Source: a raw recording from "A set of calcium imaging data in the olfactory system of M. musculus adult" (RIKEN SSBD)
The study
A collection of in vivo two-photon GCaMP recordings from adult mice, covering sensory neuron cell bodies, their axon terminals in olfactory bulb glomeruli, and mitral/tufted cells. It compares activity during nasal airflow with activity during odors at several dilutions.

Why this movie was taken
It is one trial of an odor series, not chosen for what it shows. The mouse is tracheotomized, with artificial sniffing at one cycle per 0.6 s (inferred). GCaMP3 reports calcium in mitral/tufted cells, probably dendrites in glomeruli (inferred). The odor, "Hex" 1:100 (hexanoic acid or hexanal, from the file label), lasts 12 s; its timing was not recorded, and onset near 55 s is only inferred from signal timing in sampled trials. Both panels show the same 453 x 24 µm strip, 0.66 µm per pixel, enlarged 3x. Top: fluorescence in gray. Bottom: dF/F against the 48-53 s mean (black no change, red to yellow to white increase, blue to cyan decrease), blurred by 4 µm, detector offset not subtracted. Frames are 0.103 s apart, each the mean of three scans, from 48.0 to 75.8 s of an 81 s recording. Motion and bleaching are uncorrected.

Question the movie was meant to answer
Does fluorescence along this strip change around the odor period, and if so where, when and in which direction?

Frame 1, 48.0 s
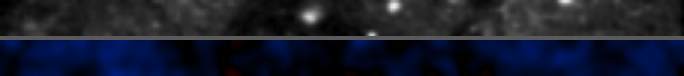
Mitral and tufted cells are the output neurons of the olfactory bulb. Each typically sends its main dendrite into one glomerulus, where axons of sensory neurons sharing one odorant receptor release glutamate onto it. Periglomerular and short-axon cells add inhibition there, and granule cells inhibit the lateral dendrites and somata deeper down. An odor can therefore excite some glomerular channels while suppressing others. Airflow alone can also drive the circuit, because sensory neurons respond to mechanical stimulation as well as odorants, so artificial sniffing can pace mitral/tufted activity before any odor arrives. The trial asks how the "Hex" odor changes that ongoing activity.

For now the cells are in their pre-odor state. GCaMP3 fluorescence is diffuse along most of the strip, as expected of intermingled dendrites, and the strip is long enough to cross several glomeruli. The darker gaps may be glomerular borders or vessels. The few compact bright spots, roughly 10 µm across, could be tufted cell bodies or thick dendrites cut in cross-section; their brightness alone does not show high activity. Calcium sits slightly below the baseline mean over broad patches, with no strong local increase. This could be a low phase of sniff-paced activity, but one frame cannot separate that from slow drift or tissue movement.

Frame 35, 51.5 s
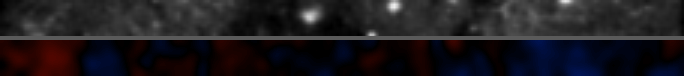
The mitral/tufted network is already pulsing before any odor. GCaMP3 signal in the brightly textured neuropil and in the neuropil toward the opposite end rises and falls together by about 6% every 0.6 s, which is the inferred sniff period, so nasal airflow probably paces it. In anesthetized mice, many tufted cells and some mitral cells lock their calcium to sniffs without odor [PMC7378796], and the main source is thought to be the mechanical sensitivity of sensory neurons [PMC8007577].

The neuropil around the compact bodies, between these stretches, follows more weakly, by about 2%. The isolated compact body changes by 1% or less. A focus shift should dim such a small bright structure more than diffuse neuropil, and sideways movement at this rhythm is under 0.1 µm, so movement is an unlikely main cause, although focus was not measured directly. At 51.5 s the textured neuropil is falling while the extreme opposite end is still positive. That end peaks about 0.05 s later and its last pulse was unusually large, so the difference is one of timing and does not show independent activity. This rhythm sets the level that any odor response must exceed.

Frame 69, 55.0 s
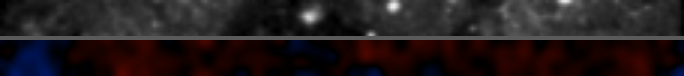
The mitral and tufted cells have not yet shown an odor response; their sniff-paced pulsing simply continues. GCaMP3 signal in the textured neuropil and the patch toward the opposite end still rises and falls in step every 0.6 s by roughly 6%. The broad rises at about 53.1 and 54.9 s are crests of this rhythm, with ordinary troughs between them, so neither is a response. The repeated sign changes at the opposite end belong to the same rhythm.

The extreme opposite end is below baseline at 55.0 s because its average has sagged over the last two cycles, a slow drift too small to interpret. Each airflow pulse probably drives a weak mechanical volley from sensory neurons into many glomeruli at once, which would explain why distant stretches move together. The inferred odor onset is about now. Even if that is right, the first odor-laden sniff, receptor transduction and GCaMP3's rise must come before any visible signal.

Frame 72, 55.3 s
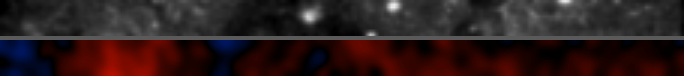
The mitral/tufted dendrites of one stretch of neuropil may be starting to take up calcium, the first candidate for an odor response. The rise at 55.0 s was not its start: GCaMP3 signal fell to or below baseline along most of the strip at 55.1 and 55.2 s, as the airflow rhythm predicts for a trough. At 55.3 s the patch near the end opposite the textured region reaches about +13%, beyond the 7% that its pre-odor pulses attained, while the textured neuropil is only at +3%. The extreme end beside the patch stays below baseline.

The strongest part of the patch spans roughly 40 µm, compatible with a glomerulus receiving receptor-specific input. The rise begins about 0.2 s before the next expected sniff crest, which fits odor arriving with an inhalation. Three other trials with the same odor start at the same point in the sniff cycle. One frame cannot establish a response; it must persist.

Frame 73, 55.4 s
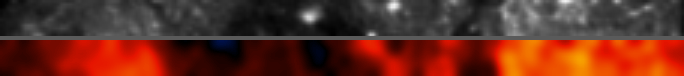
Mitral/tufted dendrites in the brightly textured neuropil are now taking up calcium together, the first strong candidate odor response. Within one 0.1 s frame, GCaMP3 signal there goes from near baseline to about +40%, several times its airflow-paced swings. The rise spans about 120 µm, stops sharply at the darker gap on one side and runs out of the strip on the other, so its full extent is unknown; it is compatible with one large glomerulus or two neighbors. The patch toward the opposite end has persisted and strengthened to about +30%. The middle neuropil around some compact bodies rises less and the isolated body hardly changes, so a shared focus shift is an unlikely explanation.

Such a fast, synchronous rise probably reflects a volley of sensory glutamate, with depolarization and spikes opening calcium channels throughout the dendritic tufts. The opposite patch led by a frame or less, as it does in three other trials with this odor, so the order is probably real. Earlier sensory input could explain it, but the lead is too short to name a cause. A stronger airflow response remains possible until the signal outlasts a sniff.

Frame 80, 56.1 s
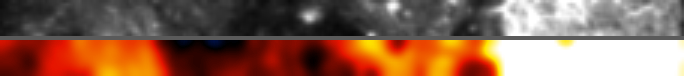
Mitral/tufted dendrites in the textured neuropil are now in a strong, sustained calcium response. GCaMP3 signal climbs steeply from 55.4 to 55.8 s, exceeds the dF/F display range and stays there through 56.1 s. It has outlasted one inferred sniff with no visible collapse, and airflow produced nothing like it earlier, so odor-driven input is now the best explanation. Continued sensory glutamate probably sustains firing, while GCaMP3's slow decay smooths over individual volleys; clipping could also hide sniff-paced modulation. The half nearer the dark gap brightens more steeply, perhaps from denser active dendrites or a second glomerulus.

The opposite patch and the neuropil around some compact bodies behave differently: their modest signal dips together near 55.8 s and strengthens again by 56.1 s. That fits weaker input arriving with successive sniffs, though shared focus shifts could contribute. The isolated compact body stays near baseline, so the excitation is selective; no clear suppression has appeared.

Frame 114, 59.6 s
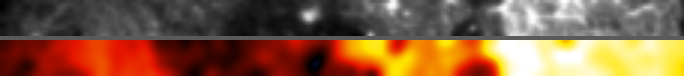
The mitral/tufted dendrites remain active, but their glomerular channels now follow different slow time courses beneath a shared sniff rhythm. In the textured neuropil the response slowly relaxes. The half farther from the dark gap begins to fall below the dF/F ceiling from about 57 s, at first only between pulses, and parts of the nearer half follow by 59.0 s. The farther half may have peaked lower rather than decayed faster; clipping hides which.

Averaged over sniffs, the opposite patch fades from about +37% to +25%, while the middle neuropil around the compact bodies builds from about +43% to +54%. Both still rise and fall by about 20% every 0.6 s, nearly in step, as expected if each sniff delivers a fresh sensory volley. Opposite slow trends in two regions make uniform bleaching or a common focus drift poor explanations.

If odor is still flowing, the decline is probably adaptation. In mouse bulb, habituation to longer odor exposure was traced to reduced output of the sensory neurons themselves [PMC4585128]. The slow build-up in the middle may reflect recruitment of excitation or release from inhibition. The isolated body keeps its brightness.

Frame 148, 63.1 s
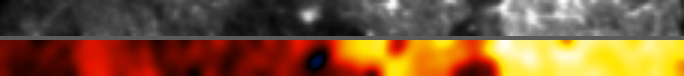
The odor response is in its sustained phase: the mitral/tufted dendrites of the textured neuropil stay strongly excited, pulse with every sniff, and slowly lose calcium. Now that the signal is mostly within the display range, swings of about 30-40% every 0.6 s are visible, and the average declines steadily, from about +144% to +115% beside the dark gap. The middle neuropil continues to build, to about +66%, and pulses too. The opposite patch has settled near +23% with pulses of about 20%; its partial recovery near 62.0 s is one of them.

The textured neuropil now peaks when the opposite patch is at its low point, although the two rose together before odor. The odor has therefore shifted the timing of one channel by nearly half a sniff. Differences in sensory latency or feedforward inhibition could do this; in anesthetized mice, mitral and tufted cells already prefer different sniff phases [PMC7378796].

The isolated body now shows a decrease on its flank, but the tissue has shifted about 1 µm since baseline and the body's own brightness is unchanged within about 3%. This is displacement, with no evidence of suppression.

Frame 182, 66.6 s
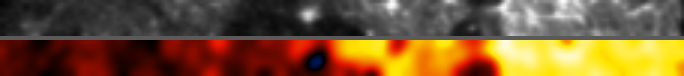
The strongly driven mitral/tufted dendrites continue to pulse with each sniff while adapting more slowly. Beside the dark gap, GCaMP3 signal in the textured neuropil swings by about 35% every 0.6 s, and its sniff average still falls, from about +115% to +90%, so the dendrites have not reached a steady state. Each sniff probably delivers a volley of sensory glutamate, and pumps and inhibition lower calcium before the next one. The same dendrites were brighter before, so indicator saturation is unlikely to set this level.

The middle neuropil holds an elevated level near +65-70% with pulses of about 20%. The opposite patch declines only slightly on average; its partial recovery at 65.4 s and its low at 66.6 s are opposite phases of its own pulses, which remain half a cycle out of step with those of the textured neuropil. Imaging of mitral/tufted tufts with GCaMP3 elsewhere also found respiration-rate power before odor and more of it during odor [PMC4429559]. The isolated body keeps its brightness, and its flanking decrease persists with the tissue's roughly 1 µm shift. The inferred odor end is near 67 s.

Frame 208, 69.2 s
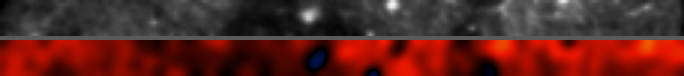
The odor-driven excitation of the mitral/tufted dendrites is now ending, close to the inferred odor offset near 67 s, and each channel lets go differently. The middle neuropil reaches a last pulse at 66.9 s, loses its sniff rhythm almost at once, and falls from about +80% to +20% by 69.2 s. The textured neuropil keeps pulsing every 0.6 s with declining crests, about +100% at 67.2 s, +90% at 67.7 s and +52% at 68.9 s beside the dark gap; 69.2 s lies near a trough. Sniffs therefore probably still carry residual odor to this channel, while drive to the middle has stopped.

A third stretch, the neuropil between the opposite patch and the dark surroundings of the isolated body, does the reverse. It had risen only about 10% during the odor, but climbs to about +24% between 67.2 and 68.1 s and then subsides. Three other trials with this odor show the same increase, so it is probably a true off-response, perhaps from cells released from inhibition. Other recordings found mitral/tufted cells that respond to falling odor concentration [PMC6397952].

The opposite end keeps pulsing, and its brightening around 67.5 s is one crest. The isolated body's brightness is unchanged.

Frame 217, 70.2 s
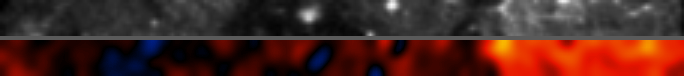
The odor-responsive mitral/tufted dendrites are still being excited once per sniff as the response dies away. GCaMP3 signal in the textured neuropil peaks at 69.5 s (about +42%) and 70.2 s (about +36%), with troughs near +15-20% at 69.3 and 69.9 s. These pulses continue the rhythm seen during the odor, but because the underlying level has fallen they now return much closer to baseline. Each sniff probably draws in lingering odor and triggers a brief sensory volley, with calcium clearing between volleys.

The opposite end peaks as the textured neuropil dips and dips as it peaks, the same half-cycle offset seen during the odor. Sensory input or inhibition timed differently in the two channels fits this. Tissue movement is a weaker explanation, because the isolated body's brightness does not change at this rhythm. The middle neuropil falls to about +10% without clear pulses, the off-response beside the isolated body's dark surroundings ends by about 70 s, and the opposite patch falls to baseline.

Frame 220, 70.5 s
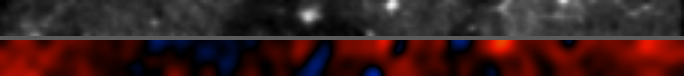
The mitral/tufted dendrites are coming down from another brief pulse of excitation. GCaMP3 signal across the textured neuropil falls in every frame from 70.2 s, from about +36% to +10% beside the dark gap by 70.5 s. This fits a short volley of sensory glutamate, after which firing stops and calcium is pumped out. GCaMP3's decay constant from high calcium has been put near 150 ms [PMC4429559], so losing most of the signal in 0.3 s needs no movement to explain it. The opposite end brightens as the pulse fades, keeping its half-cycle offset.

The isolated body gives direct evidence of a slower displacement: it is flanked by an increase on the side away from the textured neuropil and a decrease on the side toward it, and another bright body shows the same pair. The body sits nearly 1 µm from its baseline position, a shift that developed mostly between 57 and 64 s. It has kept its own brightness, so this standing shift says nothing about inhibition. The middle neuropil stays weakly positive, without following this fall.

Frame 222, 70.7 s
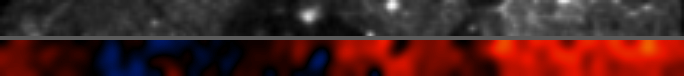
The mitral/tufted dendrites of the textured neuropil are being excited again on the next sniff. GCaMP3 signal rises modestly by 70.6 s and to about +27% by 70.7 s, across the whole stretch up to the dark gap. The pulse arrives on the same 0.6 s schedule that has run through the odor period, so airflow, probably carrying residual odor, is still releasing a fresh volley of sensory glutamate each time.

The middle neuropil strengthens to about +15% at 70.6 s and holds, a small rise on its own slower schedule. The opposite end dims by 70.7 s, keeping the half-cycle offset between the two ends. The paired increase and decrease around the isolated body persists through both trough and rise, as expected of a standing shift, which cannot by itself produce a pulse.

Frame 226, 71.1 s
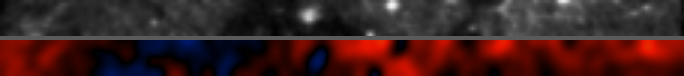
The mitral/tufted dendrites of the textured neuropil complete another sniff-paced pulse: GCaMP3 signal peaks at 70.8 s (about +35%), slips at 70.9 s, then falls to about +11% by 71.1 s. Each sniff probably still delivers enough residual odor to release a brief volley of sensory glutamate, after which firing stops and calcium is cleared.

The middle neuropil stays almost steadily positive at about +15-19% through rise and fall, so its dendrites are not following this rhythm, although they did while the odor was on. Slow, weak drive could hold it there. The extreme opposite end is low around the textured peak and recovers by 71.1 s, the same opposed timing as before.

The residue beside the dark gap may partly be displacement: the standing shift shown by the isolated body would move this bright edge toward the gap.

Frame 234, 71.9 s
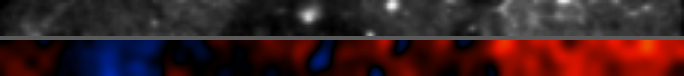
The mitral/tufted dendrites of the textured neuropil complete one pulse and begin the next, so their sniff-locked drive is holding several seconds after the inferred odor offset. GCaMP3 signal peaks near 71.4 s at about +23%, falls to a weak level by 71.7 s, then jumps to about +21% by 71.9 s. The steady 0.6 s spacing supports recurrent sensory volleys over spontaneous bursting. Residual odor is the likely drive, because the swings still exceed the weak airflow rhythm present before odor and keep the half-cycle delay that appeared with the odor.

The middle neuropil weakens gradually from about +17% to +7%, ending the small rise that began near 70.6 s; fading drive or slow calcium clearance fits this. The opposite patch now averages slightly below its pre-odor level, with its dips falling near the textured peaks as before.

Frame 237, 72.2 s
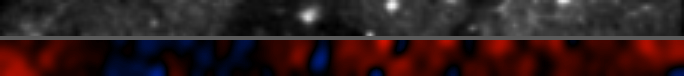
The mitral/tufted dendrites of the textured neuropil complete another sniff-paced pulse. GCaMP3 signal holds near +20% through 72.0 s, drops across the whole stretch at 72.1 s and is weak and patchy by 72.2 s, so each volley of sensory glutamate still ends before the next sniff. Crests have shrunk from about +36% at 70.2 s, as expected if residual odor is washing out. A fall of this speed is within GCaMP3's reach.

The opposite neuropil keeps its opposed timing: the extreme end is at its low point at 72.0 s and swings positive by 72.2 s as the textured pulse fades, while the neighboring patch stays slightly below baseline on average. The middle neuropil remains weakly positive with little change. The isolated body's paired increase and decrease persists unchanged, so the standing tissue shift has not reversed.

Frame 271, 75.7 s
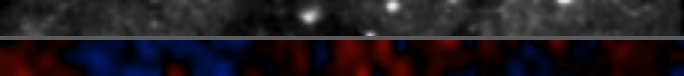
The mitral/tufted dendrites of the textured neuropil return to their pre-odor average calcium while still pulsing with each sniff. GCaMP3 crests there shrink from about +17% at 72.5 s to +12% at 73.1 s, and from 74 s they settle at +4-8%, with troughs equally far below baseline. Residual odor is probably washing out. The remaining swings are as small as the airflow rhythm before odor, but they still oppose the opposite patch, whereas before odor the two rose together. Some weak odor drive or a lingering change in the circuit may hold this timing; movement alone would not be expected to reverse it.

The opposite patch settles about 8% below its pre-odor level, and its pulses are about half their pre-odor size, while those at the extreme end are unchanged. Three other trials show a similar decrease, and the next trial begins at normal brightness, so permanent bleaching does not explain it. Post-odor adaptation or inhibition is probable, though a recurring tissue shift cannot be excluded. The middle stays weakly positive. The residue beside the dark gap has nearly gone although the isolated body remains displaced, so displacement was probably not its main cause.

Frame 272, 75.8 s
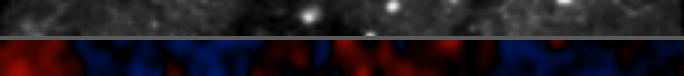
The mitral/tufted dendrites of the textured neuropil are back at about their pre-odor average calcium level, still rising and falling weakly with each sniff. Their GCaMP3 signal slips from near baseline to slightly below it within 0.1 s, the falling side of a small pulse that crested at 75.6 s. The extreme opposite end brightens in the same frame, keeping the opposed timing seen since the odor. The swings match the airflow rhythm before odor in size but not in relative timing.

The middle neuropil stays weakly positive, the opposite patch slightly below its pre-odor level, and the isolated body's paired pattern persists, so some displacement since baseline remains. Overall, this trial shows strong, selective excitation of the textured neuropil, probably odor-driven, with adaptation beneath sniff-locked pulses that run throughout the record. The other regions respond more weakly and on their own schedules, including one that rises at odor offset. The small late decrease in the opposite patch is probably real but not proven to be inhibition.

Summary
Mitral and tufted cells receive glutamate from sensory axons in glomeruli, and local inhibitory neurons shape their output. From 48.0 to 55.2 s, GCaMP3 already reported a weak rhythm of about 6% every 0.6 s, in step at both ends of the strip, probably driven by nasal airflow. Calcium then began to rise beyond this rhythm in a patch of neuropil toward the opposite end (55.3 s) and rose abruptly in the textured neuropil (55.4 s). The textured response exceeded the display ceiling by 55.8 s and declined slowly from about 57 s, while pulsing with every sniff. Sensory adaptation, with inhibition, probably explains the decline. The middle neuropil built up over about 6 s and then held, while the opposite patch faded.

Near 67 s, close to the inferred odor offset, the middle neuropil lost its rhythm and fell, and the textured neuropil began a decline through ever smaller sniff-paced pulses, reaching its pre-odor average from about 74 s. The neuropil between the opposite patch and the isolated body's dark surroundings instead rose briefly, peaking near 68 s, as an off-response. Glomerular identity, cell type, sniff period and odor timing remain inferred.

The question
Fluorescence does change around the inferred odor period, and the main change is an increase. It is strongest across about 120 µm of textured neuropil, bounded by a dark gap on one side and cut by the end of the strip on the other: near baseline at 55.3 s, about +40% at 55.4 s, above the display range around 56 s, about +90% on average at 66.6 s beside the gap, and back to baseline from 74 s. The opposite patch and middle neuropil increase less. One stretch rises mainly after odor, to about +24% at 68 s. The opposite patch ends about 8% below its pre-odor level; the decrease recurs in three other trials and recovers by the next trial, so post-odor adaptation or inhibition is probable but not established. The isolated body's apparent decrease is a tissue shift of about 1 µm.

The movie answers where, when and in which direction clearly for the main increase, and three other trials with the same odor repeat its timing. Odor causation is less certain, because odor timing is unrecorded and there is no airflow-only control.

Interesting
First, the sniff rhythm is present throughout, but the odor changes its timing. Textured and opposite neuropil pulse together before odor and half a cycle apart during it, and they stay opposed to the end of the record, as in three other trials. I am fairly confident that this is largely neural, because the bright isolated body hardly changes at this rhythm and movement alone should not reverse its sign. Differences in sensory latency or inhibition could cause the delay. Recorded airflow, with a calcium-insensitive reference fluorophore, would test this.

Second, regions follow different time courses: the textured neuropil declines, the middle builds, the opposite patch fades, and another stretch responds at offset. The off-response appears in all four trials, so I am confident of it, but not of its cause; release from inhibition or cells tuned to falling concentration [PMC6397952] could explain it. Varying odor duration, and blocking inhibition locally, would help.

Third, the opposite patch responds slightly before the textured neuropil, by a frame or less, in all four trials. My confidence in the order is moderate, because the lead is near the frame interval and the patch starts on its own airflow upstroke. Faster imaging of sensory terminals and mitral/tufted dendrites, aligned to recorded sniffs, would show whether the lead arises in the sensory input.

